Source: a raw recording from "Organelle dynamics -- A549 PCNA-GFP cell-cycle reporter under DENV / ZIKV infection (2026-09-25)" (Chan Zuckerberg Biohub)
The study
Live A549 human lung adenocarcinoma cells, endogenously tagged with PCNA-GFP, were left uninfected or infected with Dengue or Zika virus at MOI 5 (70,000 cells seeded per well) and imaged in 3D on the mantis label-free and light-sheet microscope. There are 33 fields per condition, one well each.

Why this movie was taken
It is one of many fields in a collection on organelle and cell-cycle dynamics during infection, and was not chosen for what it shows. Condition: Zika virus, MOI 5. Left panel: PCNA-GFP (white), a reporter of S-phase DNA replication foci; archive projection that may not span the full cell depth, reduced in size, gamma 0.55, brightest parts may saturate. Right panel: label-free phase of the same field, one plane. No channel reports which cells are infected. 91 frames, 30 min apart, 3 h to 48 h after infection; infection precedes the first frame. 0.227 µm per pixel. Contrast is fixed across movies; bleaching, drift and focus are uncorrected. Fields of a well may overlap, so they are not independent replicates.

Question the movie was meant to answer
How, if at all, do PCNA signal, cell-cycle behaviour and cell appearance change over time in a culture exposed to Zika virus?

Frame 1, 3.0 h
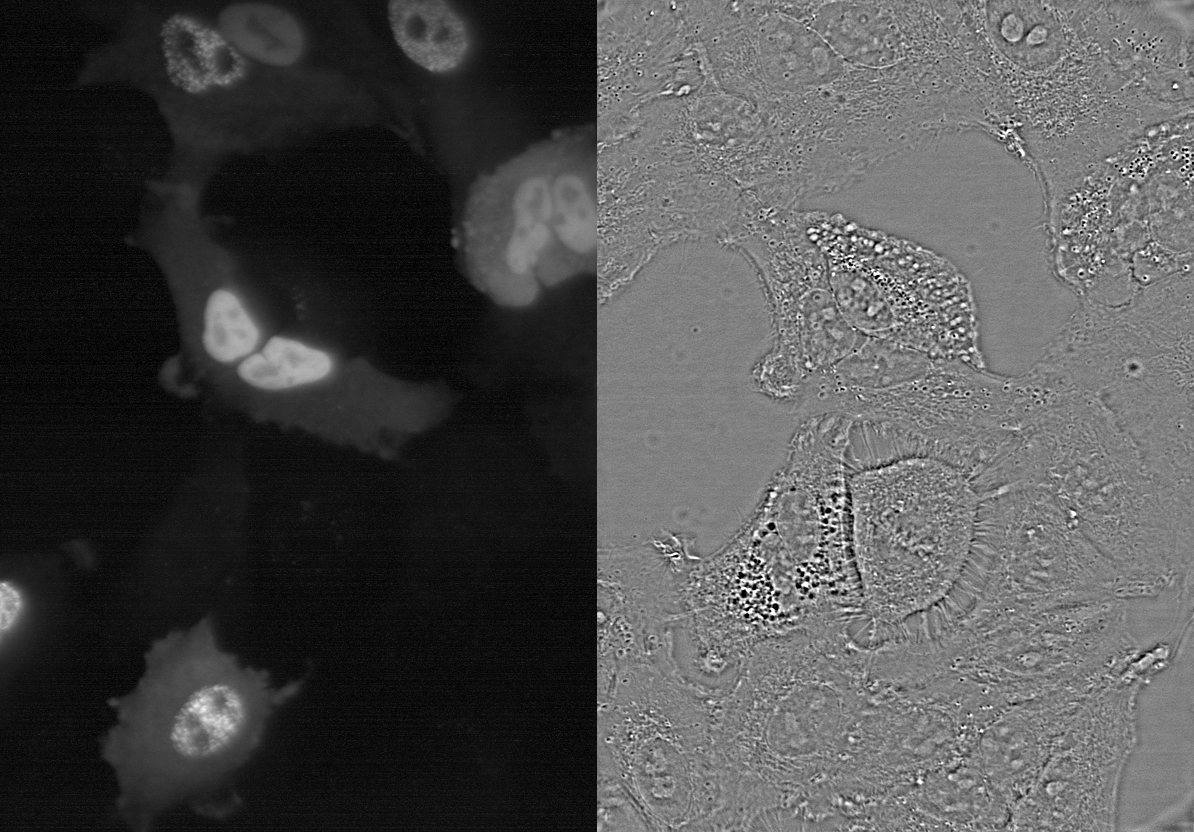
A549 cells form a loose epithelial sheet here, and PCNA-GFP reports their DNA replication. PCNA is a ring-shaped clamp that holds polymerases on DNA. In S phase it concentrates at replication sites as foci; in G1 and G2 it is diffuse in the nucleoplasm and largely absent from nucleoli. Zika, by contrast, copies its RNA on remodelled ER membranes in the cytoplasm, so the experiment asks whether infection there disturbs replication, division or survival.

At 3 h the culture is asynchronous. Four nuclei carry PCNA foci, placing those cells in S phase, while the bright neighbouring pair is smooth with dark nucleoli, so those cells are in G1 or G2. Whether the pair are sister cells or one binucleate cell is unclear. A large cell at the field's edge has lobed or multiple nuclei and substantial cytoplasmic PCNA, perhaps a polyploid cell. Many cells seen in phase have little detectable PCNA-GFP, so tag expression is probably uneven and a dark nucleus says nothing about cycle stage.

Most cells are spread and attached. One has contracted, leaving retraction fibres, possibly entering mitosis; its neighbour is packed with dense droplets, probably lipid. At 3 h, such differences more likely reflect prior variation than virus, and this frame cannot identify infected cells.

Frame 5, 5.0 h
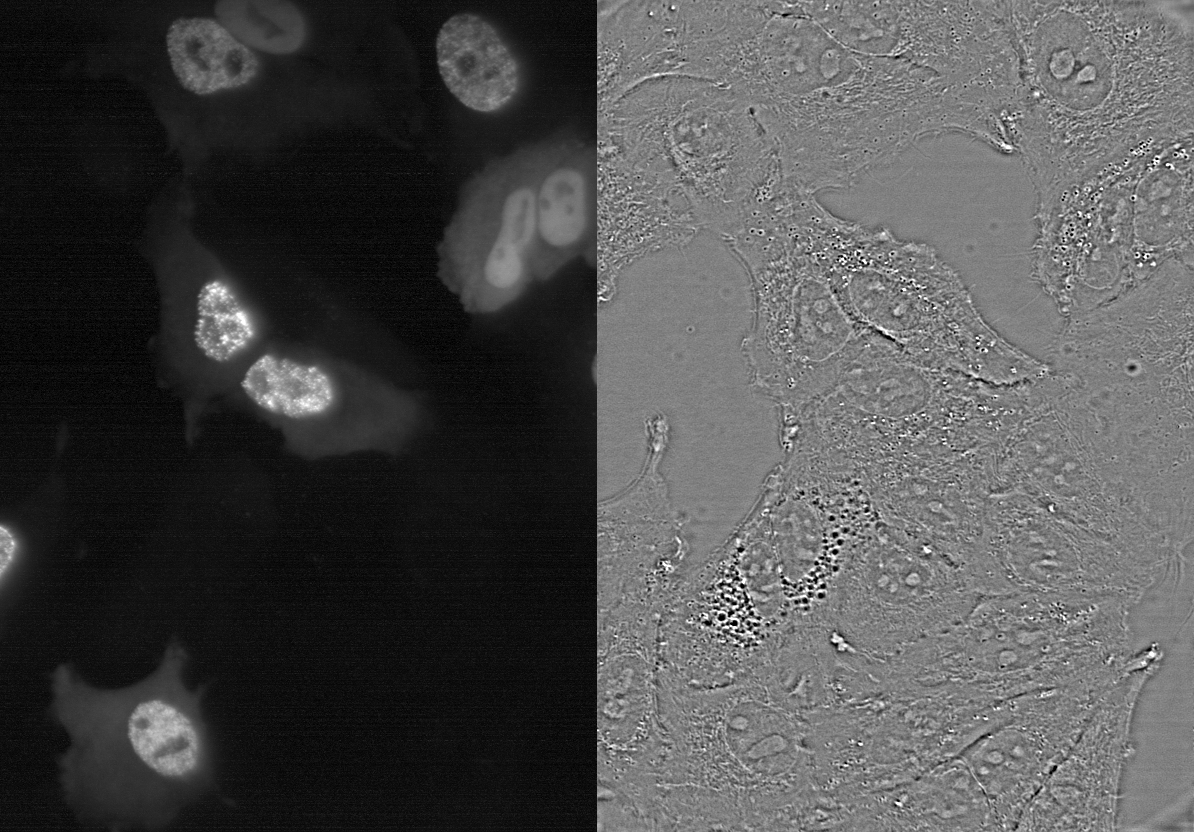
The paired bright nuclei begin DNA replication together. Their PCNA is still smooth at 4.5 h, but by 5.0 h both are filled with bright foci, as PCNA is loaded onto newly fired origins. The pair was therefore in G1, resolving the earlier G1-or-G2 ambiguity. Entry within the same half hour suggests either sister cells with matched G1 lengths or two nuclei sharing one cytoplasm.

The four cells already in S phase remain there, with foci now finer and less contrasted in several, probably reflecting a shift in which chromatin is being copied. The large edge cell's nuclei stay diffuse.

The contracted cell loses its retraction fibres by 3.5 h and spreads, so it may have been finishing mitosis rather than entering it, although a transient contraction is also possible. The granular cell above the pair also flattens.

S-phase entry and spreading continue at 5 h, with no visible virus-specific damage.

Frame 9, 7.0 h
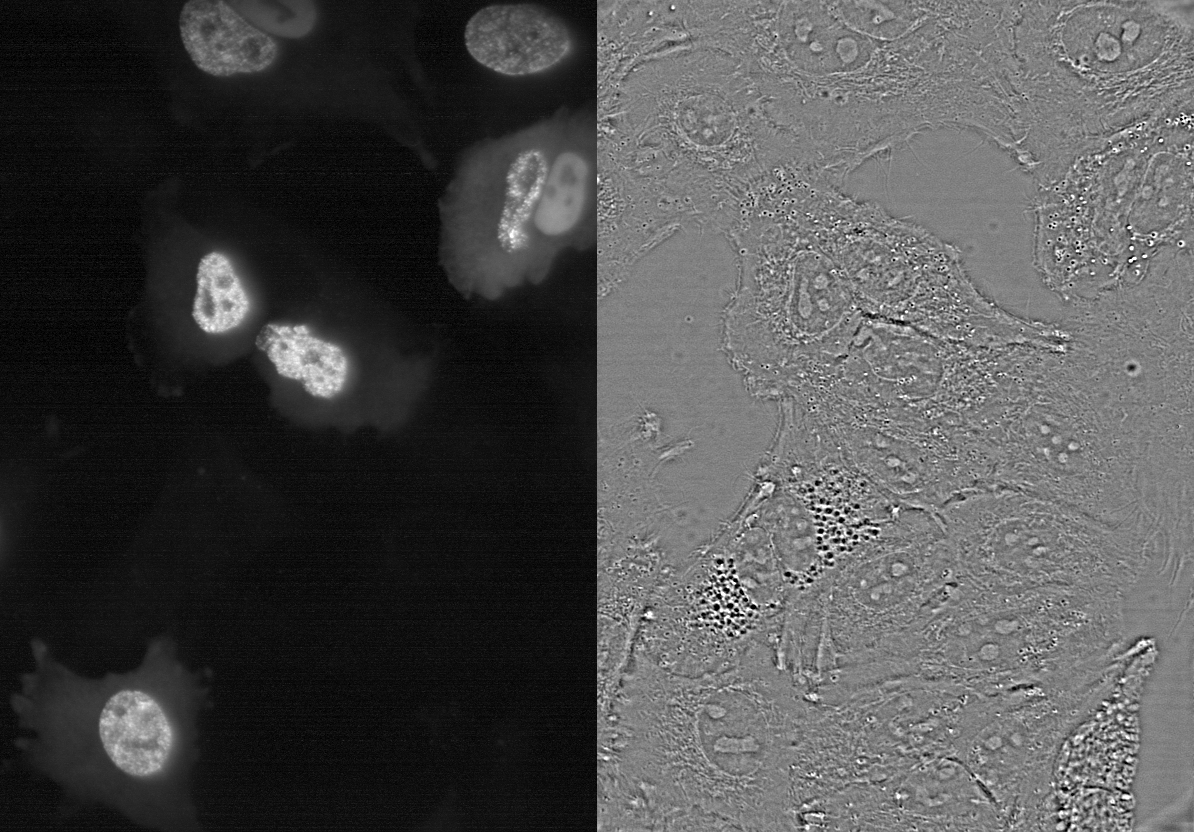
The elongated nucleus in the large edge cell begins DNA replication. Its PCNA is smooth through 6.5 h and gathered into bright foci by 7.0 h, so it had been in G1. The nucleus pressed against it stays diffuse. Nuclei sharing cytoplasm usually start S phase nearly together in cell-fusion work, so this weakens my earlier suggestion of one polyploid cell and favours two overlapping cells, unless the second nucleus follows shortly.

The earlier pair continues replicating, its foci becoming finer and more densely packed as S phase moves through more chromatin. From 5.5 h, the lower nucleus becomes lobed and indented. Squeezing as its cell moves or local weakness of the lamina could cause this; replication has not visibly stopped.

At the sheet's lower margin, a cell without detectable PCNA contracts, rounds by 6.0 h, blebs at 6.5 h and elongates again by 7.0 h. Division is plausible, with a daughter outside the field, but I see no chromosomes or cytokinesis. Its re-extension argues against completed death. Nothing here is specifically viral.

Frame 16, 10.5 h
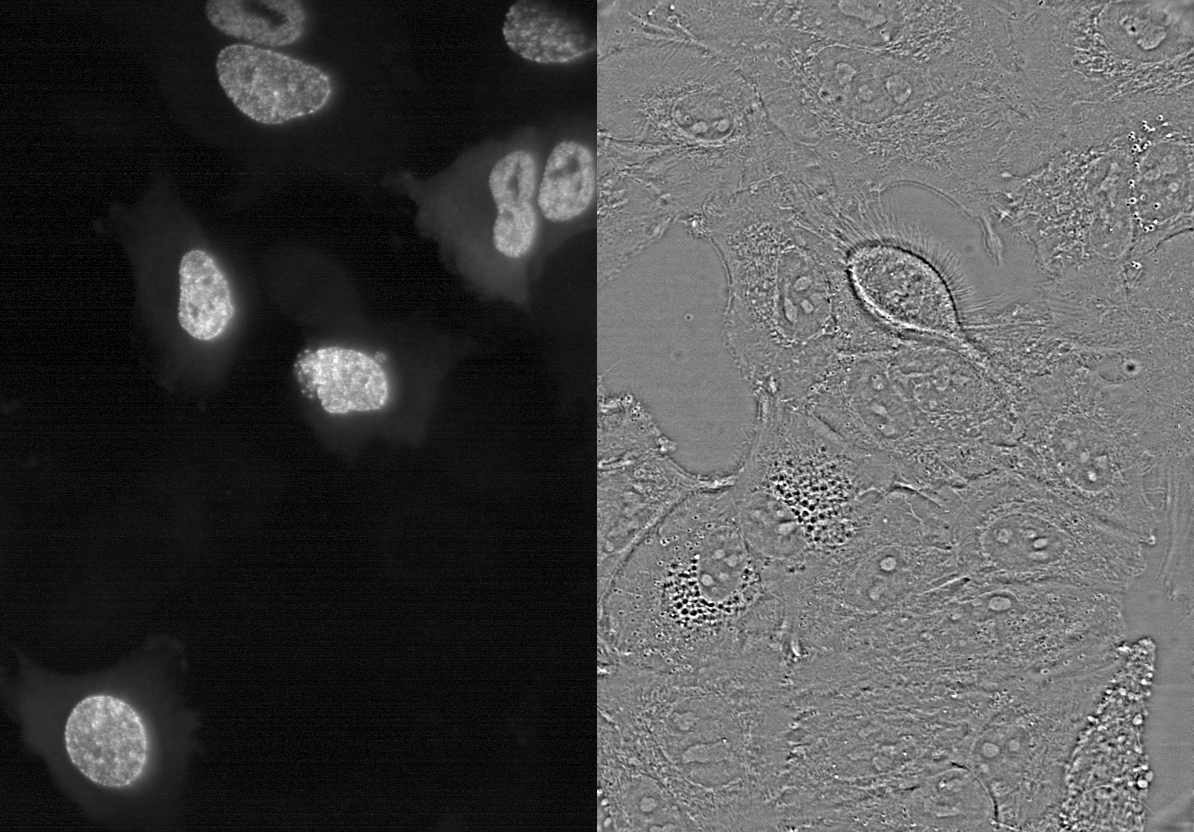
More cells enter S phase. In the large edge cell, the second nucleus is smooth through 8.0 h and carries PCNA foci by 8.5 h, about an hour and a half after its partner. I said a prompt follow-up would revive the shared-cytoplasm idea; this lag leaves both readings open. The smooth nucleus at the top of the sheet also becomes finely punctate. Two nuclei replicating since 3 h now show bright foci at the nuclear rim, consistent with mid-to-late S phase, when peripheral heterochromatin is copied.

The paired nuclei now lie in clearly separate cells, favouring sisters over a binucleate cell. The lower one becomes more compact, but small PCNA-positive bodies cluster beside it, probably nuclear blebs or micronuclei; its main body keeps replicating.

Between 10.0 and 10.5 h, a weakly tagged neighbour contracts sharply, leaving a fringe of retraction fibres. Faint PCNA fills it, as expected after nuclear-envelope breakdown, though thickening could also raise the signal. Mitotic entry is likely but chromosomes are not resolved.

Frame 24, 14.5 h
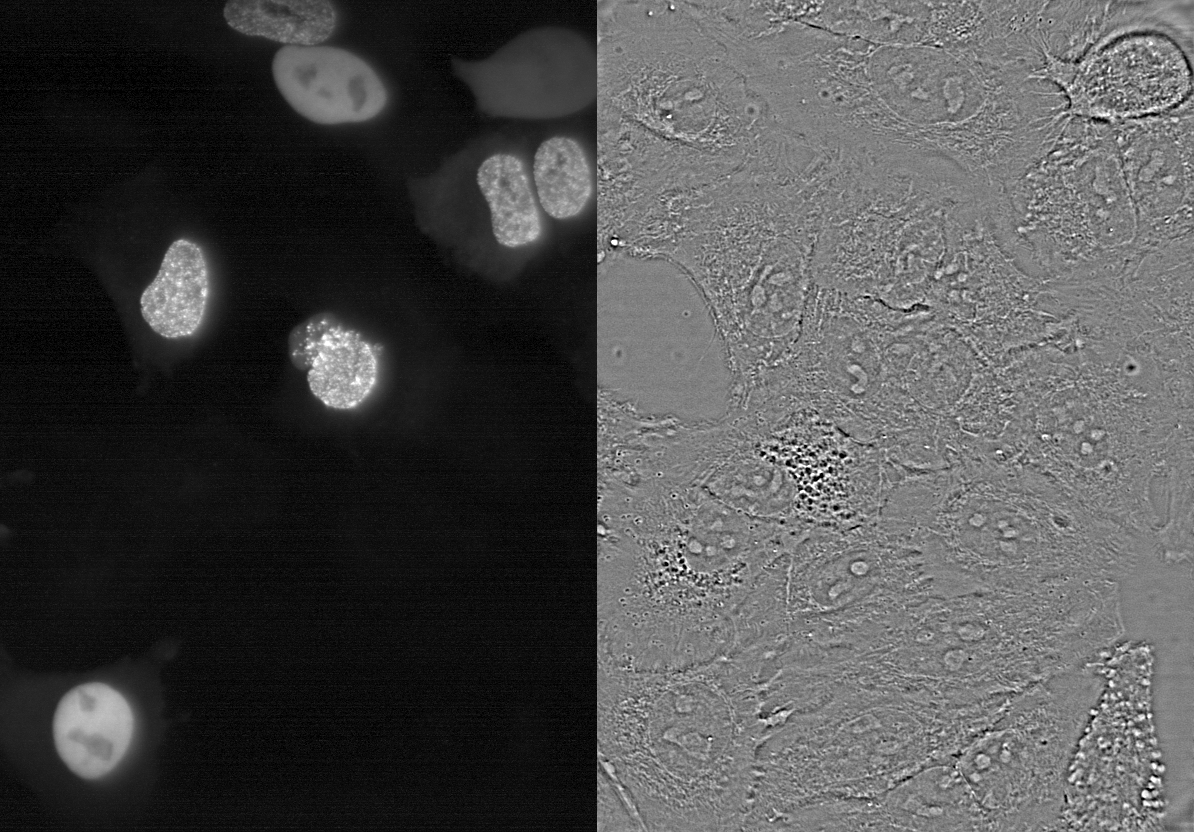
Two nuclei finish DNA replication and pass into G2. In the nucleus near the top of the sheet and the one at the bottom, PCNA gathers into fewer, larger foci through 13.0 h, then is smooth with dark nucleoli by 14.0 h. Coarse foci are typical of late S phase, when the last heterochromatin is copied; the clamp is then unloaded. The nucleus at the upper edge does this sooner, from coarse foci at 12.0 h to smooth at 12.5 h. By 14.5 h a cell there has rounded, with PCNA throughout, suggesting mitotic entry after a short G2, although this cell partly left the field.

The cell contracted at 10.5 h has flattened by 11.0 h without clear daughters, so mitosis is less certain than I suggested.

The sister nuclei keep replicating. The damaged one's protrusion enlarges and holds bright foci, suggesting that herniated or micronuclear chromatin still binds PCNA. Viral slowing of the cycle is not evident.

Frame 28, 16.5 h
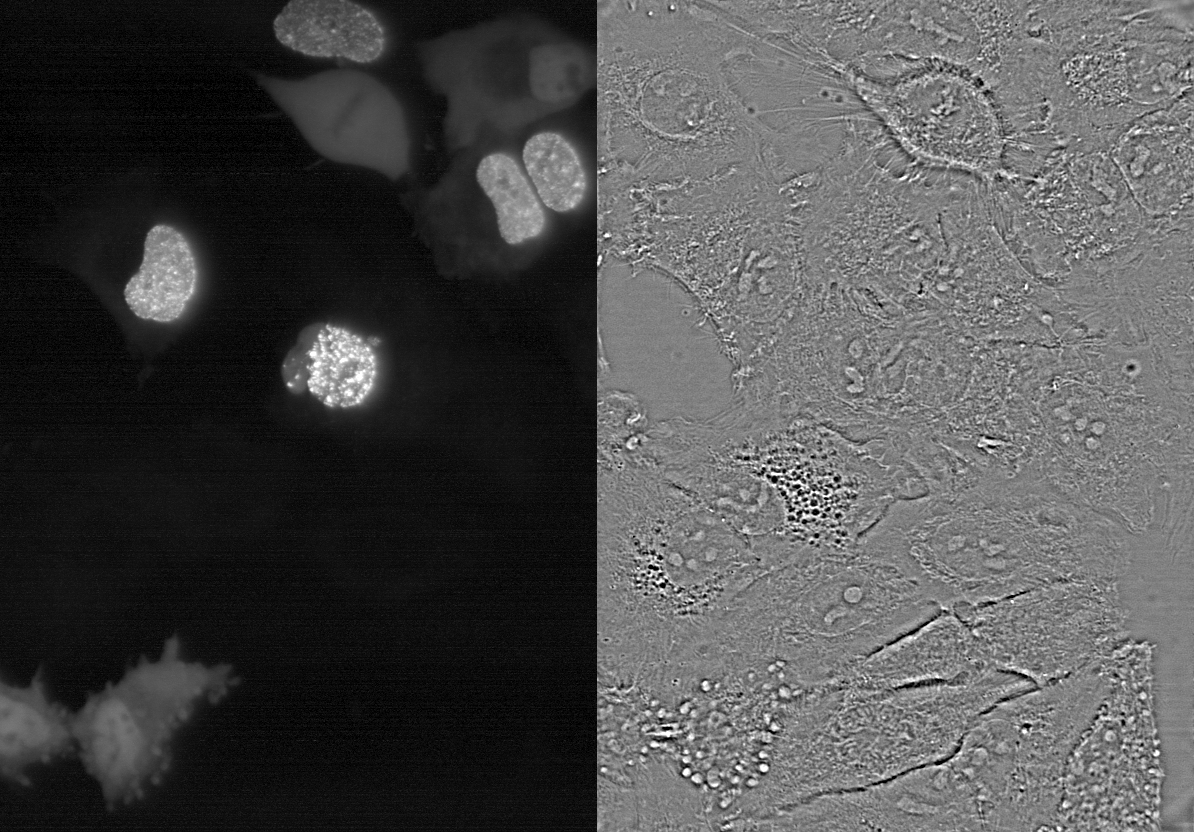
The G2 cells move into mitosis. The cell at the bottom keeps an intact nucleus at 15.0 h, but by 15.5 h it has rounded, and PCNA fills it as the nuclear envelope breaks down. By 16.0 h it has become two blebbing daughters whose nuclei are already regaining PCNA, which implies renewed nuclear import. They remain close to a narrow connection at 16.5 h, probably the cytokinetic bridge. G2 lasted roughly 1.5 h. The near-top G2 cell follows at 16.5 h, with a dark band through dispersed PCNA, probably chromosomes aligned at metaphase.

The rounded cell at the upper edge resolves into two by 15.0 h, confirming mitosis. One daughter flattens, but beside its refilling nucleus a granular, PCNA-poor zone appears by 15.5 h and flattens the facing nuclear side by 16.5 h. Zika gathers ER into large perinuclear replication compartments in other cells (PMC10754076), so this may be one, though clustered organelles after mitosis are an alternative.

An untagged cell also rounds around a central plate at 16.0 h, then flattens, probably dividing. Division machinery still works here, though infection status is unknown.

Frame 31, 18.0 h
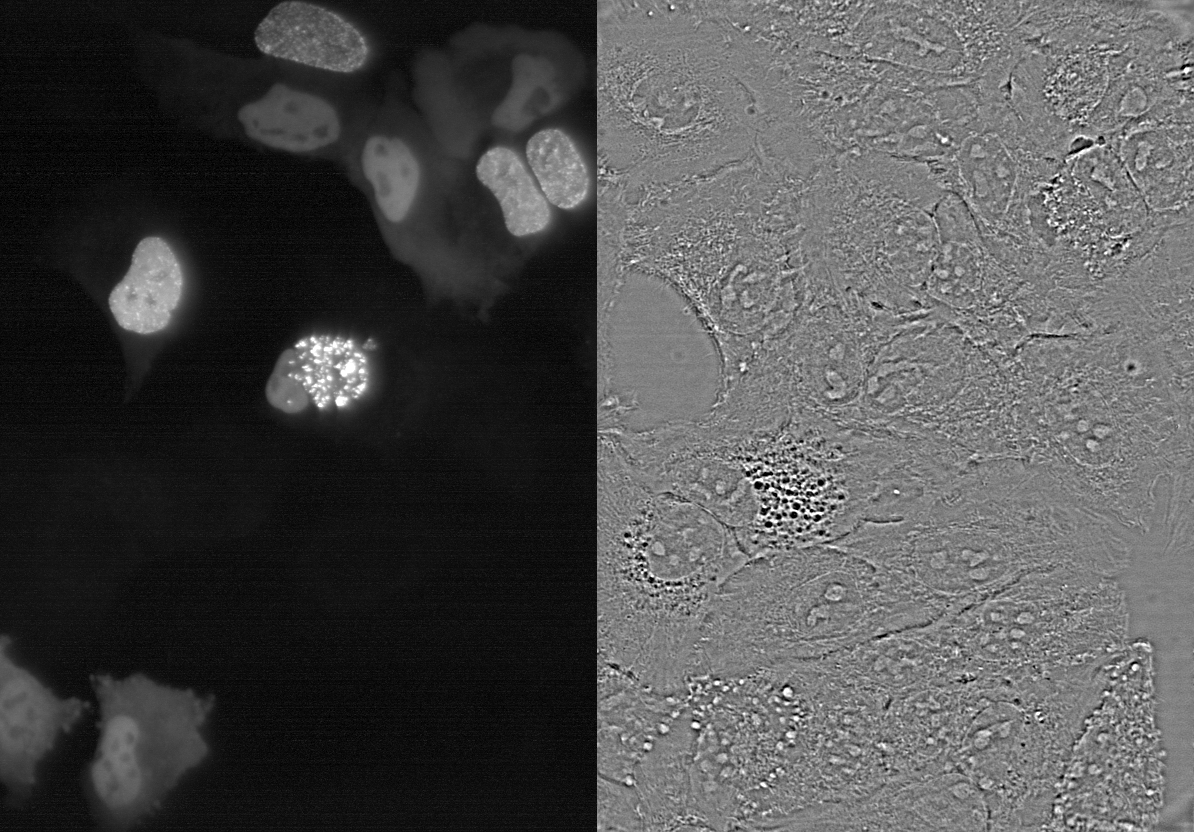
The near-top cell completes mitosis, supporting the metaphase reading at 16.5 h. Within 30 minutes its chromosomes have separated into two nuclei inside a still-blebbing cell body. PCNA is imported as their envelopes reform, and by 17.5 to 18.0 h both nuclei are smooth with dark nucleoli while the daughters flatten, as expected in early G1. The earlier pair at the bottom also spreads and pulls apart, so the bridge has probably been cut.

The sisters that began S phase together at 5 h now diverge. The intact one loses most of its foci between 17.5 and 18.0 h and its nucleoplasm fills with diffuse PCNA, so it is finishing replication after about 13 h. In the damaged one, PCNA condenses into large clumps with little left between them, while its growing protrusion becomes mostly diffuse. This could be late S phase, but stalled forks or repair would also retain PCNA. Because only this nucleus is affected, its earlier deformation is a likelier cause than a culture-wide viral effect.

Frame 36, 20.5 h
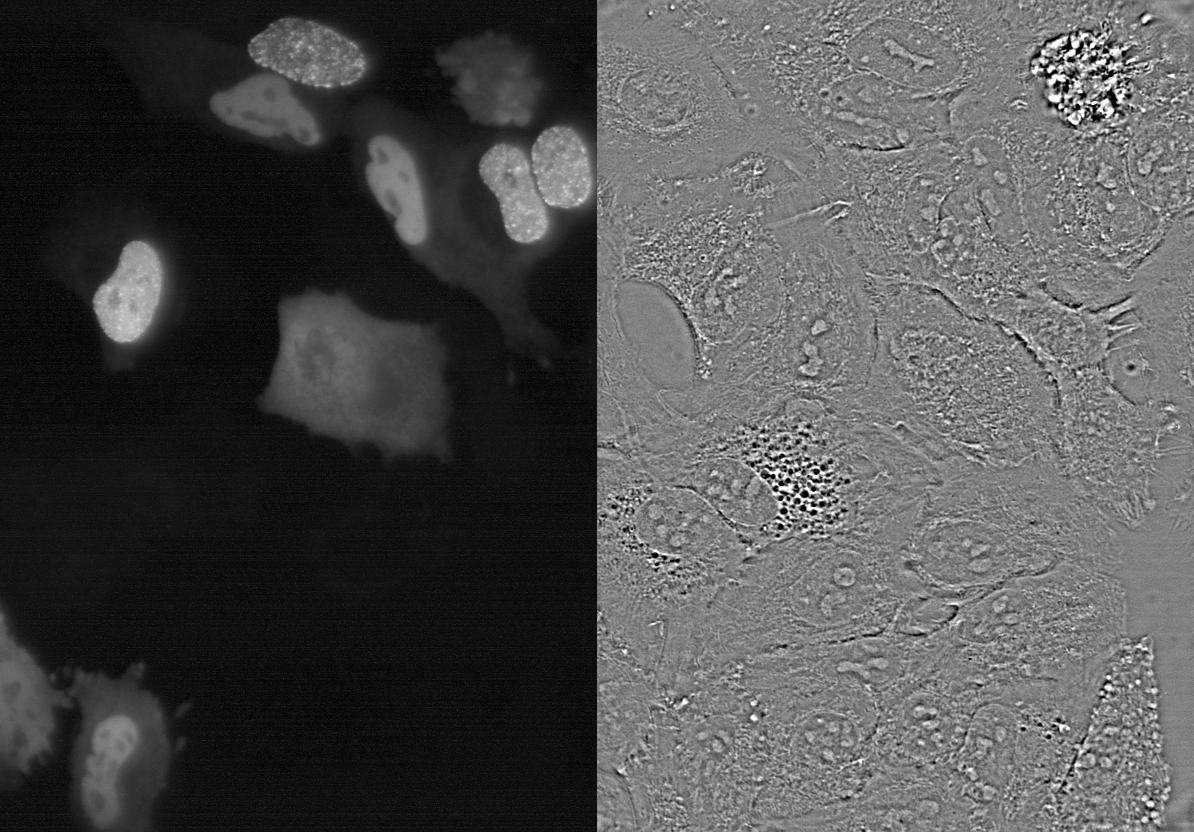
The damaged sister finishes replication and enters mitosis. Its large PCNA clumps persist at 18.5 h, shrink to scattered points by 19.0 h, and are nearly gone by 20.0 h, consistent with clamp unloading after late S phase and weakening the persistent-stalling explanation. PCNA becomes similar in the main body and protrusion, suggesting connected nucleoplasm. By 20.5 h PCNA fills a still-spread cell and nucleoli are no longer evident, so the nuclear envelope has probably broken down before rounding. G2 lasted only about 1 to 1.5 h; deformation did not prevent mitotic entry.

Its intact sister stays mostly diffuse, with sparse residual puncta. Bulk replication has probably ended there too, yet 2.5 h later it has not entered mitosis.

One upper-edge daughter, born at about 15 h, probably dies. Its nucleus becomes bent around the granular PCNA-poor zone by 18.5 h; at 20.5 h the cell abruptly shrinks into a blebbing body with PCNA-bright lumps. A viral compartment could fit that zone, but nothing here reports infection.

At the sheet's free edge, an untagged cell rounds at 20.0 h and gives way to two spiky-edged profiles by 20.5 h, probably daughters.

